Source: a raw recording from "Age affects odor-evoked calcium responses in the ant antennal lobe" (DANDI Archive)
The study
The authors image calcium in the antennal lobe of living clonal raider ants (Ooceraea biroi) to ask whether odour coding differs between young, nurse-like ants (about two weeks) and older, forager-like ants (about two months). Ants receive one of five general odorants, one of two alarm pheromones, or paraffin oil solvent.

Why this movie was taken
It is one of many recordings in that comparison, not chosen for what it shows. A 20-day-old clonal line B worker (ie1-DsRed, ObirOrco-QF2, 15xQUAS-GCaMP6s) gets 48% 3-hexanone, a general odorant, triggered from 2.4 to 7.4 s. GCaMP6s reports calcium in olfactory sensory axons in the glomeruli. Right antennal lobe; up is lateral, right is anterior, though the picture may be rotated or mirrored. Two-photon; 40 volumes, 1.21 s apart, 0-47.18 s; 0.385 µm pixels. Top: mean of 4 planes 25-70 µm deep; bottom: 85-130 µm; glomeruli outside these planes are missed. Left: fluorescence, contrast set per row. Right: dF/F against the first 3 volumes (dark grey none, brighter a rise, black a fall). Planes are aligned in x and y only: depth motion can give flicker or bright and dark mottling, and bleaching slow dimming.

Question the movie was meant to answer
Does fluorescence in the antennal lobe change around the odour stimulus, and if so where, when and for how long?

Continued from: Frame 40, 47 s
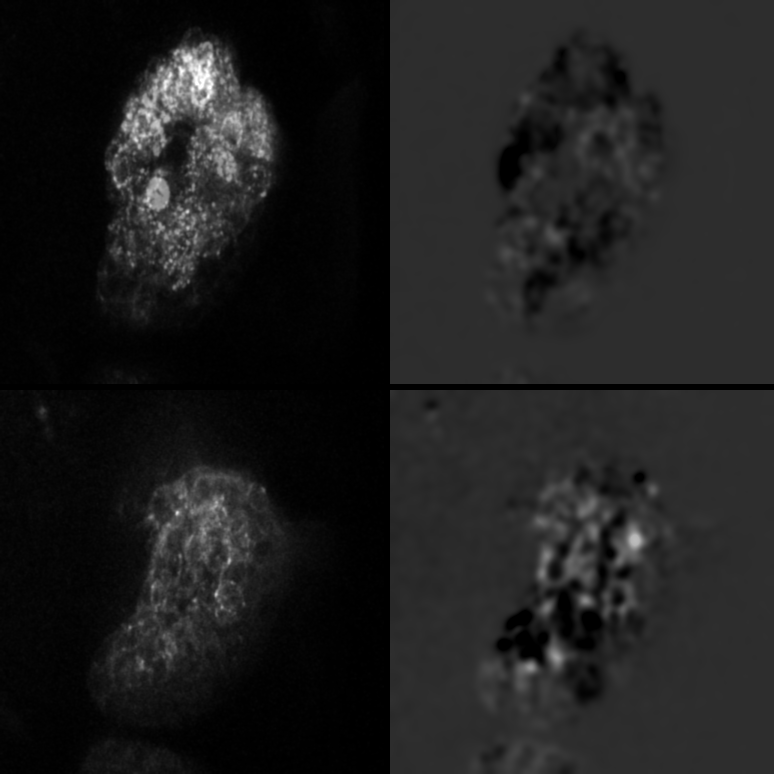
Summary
Olfactory sensory axons carry odour input from the antenna to glomeruli, and GCaMP6s reports calcium in these axons. That calcium reflects a balance between entry during firing and clearance by the terminals. At rest (0 s) the axons hold baseline calcium. Deep axons show a faint rise at 4 s and a clear one at 5 s (about 50%), some 2.4 s after the trigger. By 6 s most patches merge, and the rise grows past scheduled odour offset to a peak of about 166% at 11 s, as a concentrated odour probably engages many receptor types. It then declines slowly: about a tenth of the peak is lost by 15 s and half by about 24 s. Most of the deep lobe loses the same fraction, with only the weakest tissue fading sooner. The rise breaks into patches by 33 s and is reduced to rims and small spots at 47 s. Superficial axons at the lobe's dimmer end respond too, peaking near 80% at about 13 s; the rest change little. Residual vapour, slow receptor deactivation or slow calcium clearance could explain the long tail; the movie cannot separate them. Depth motion reshapes the rings and gaps, especially from 19 s.

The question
Yes, fluorescence rises around the stimulus; the movie answers when and broadly where, but only partly how long. The rise is absent at 0 s, clear at 5 s, widespread through the deep planes at 6 s and greatest at about 11 s. Superficial axons respond at one end only, while the compact glomerulus stays flat or dips by up to about 11%. By the end mean deep fluorescence is back at baseline, but a fifth of the tissue is still more than 10% above it, so duration is about 40 s in places. Individual responding glomeruli cannot be counted, because patches merge and planes are averaged. Depth motion and bleaching make late values uncertain: with 4-methyl-3-heptanone the same ant's deep fluorescence drifted about 30% below baseline. In that recording, with the same trigger times, one deep glomerulus rose clearly but the lobe did not, so airflow alone is an unlikely cause here, though no solvent trial was compared. The same ant's other 3-hexanone recording reached about 800% deep and 200% superficially, so size varies between trials. One trial cannot address age.

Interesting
First, the compact superficial glomerulus, bright at rest and filled throughout, never rises here. Its receptor may be tuned to other odours, high resting fluorescence could mask a small rise, or the smooth body may be an axon bundle. I am confident of the absent rise, less of the cause. In the same ant's stronger 3-hexanone trial it brightened by up to 40%, but the tissue around it had also brightened and shifted. An odour panel with a strong activator, and counterstaining its outline, would test this.

Second, deep calcium outlasts the valve by tens of seconds. I am fairly sure of this, because the decline holds at matched depths, and slow decline recurs in the same ant's repeat and two other young ants given 3-hexanone. In flies, most sensory axon responses return to baseline within 20 s (PMC5960692), yet some receptors fire for minutes after certain odours (PMC4735300). Persistent firing would mean ants keep sensing odour after the source ends. Measuring vapour with a photoionisation detector, recording antennal spikes and varying dose would separate lingering odour, firing and slow clearance.

Third, tissue across the dark cleft at the lobe's dimmer end responds by 5 s, with one patch well ahead, remains raised at 21 and 33 s, and has mostly faded by 47 s. If that side is medial, as the stated orientation suggests, it could be the opposite antennal lobe, but this is a guess. A wider field, axon tracing and stimulating one antenna would test it.

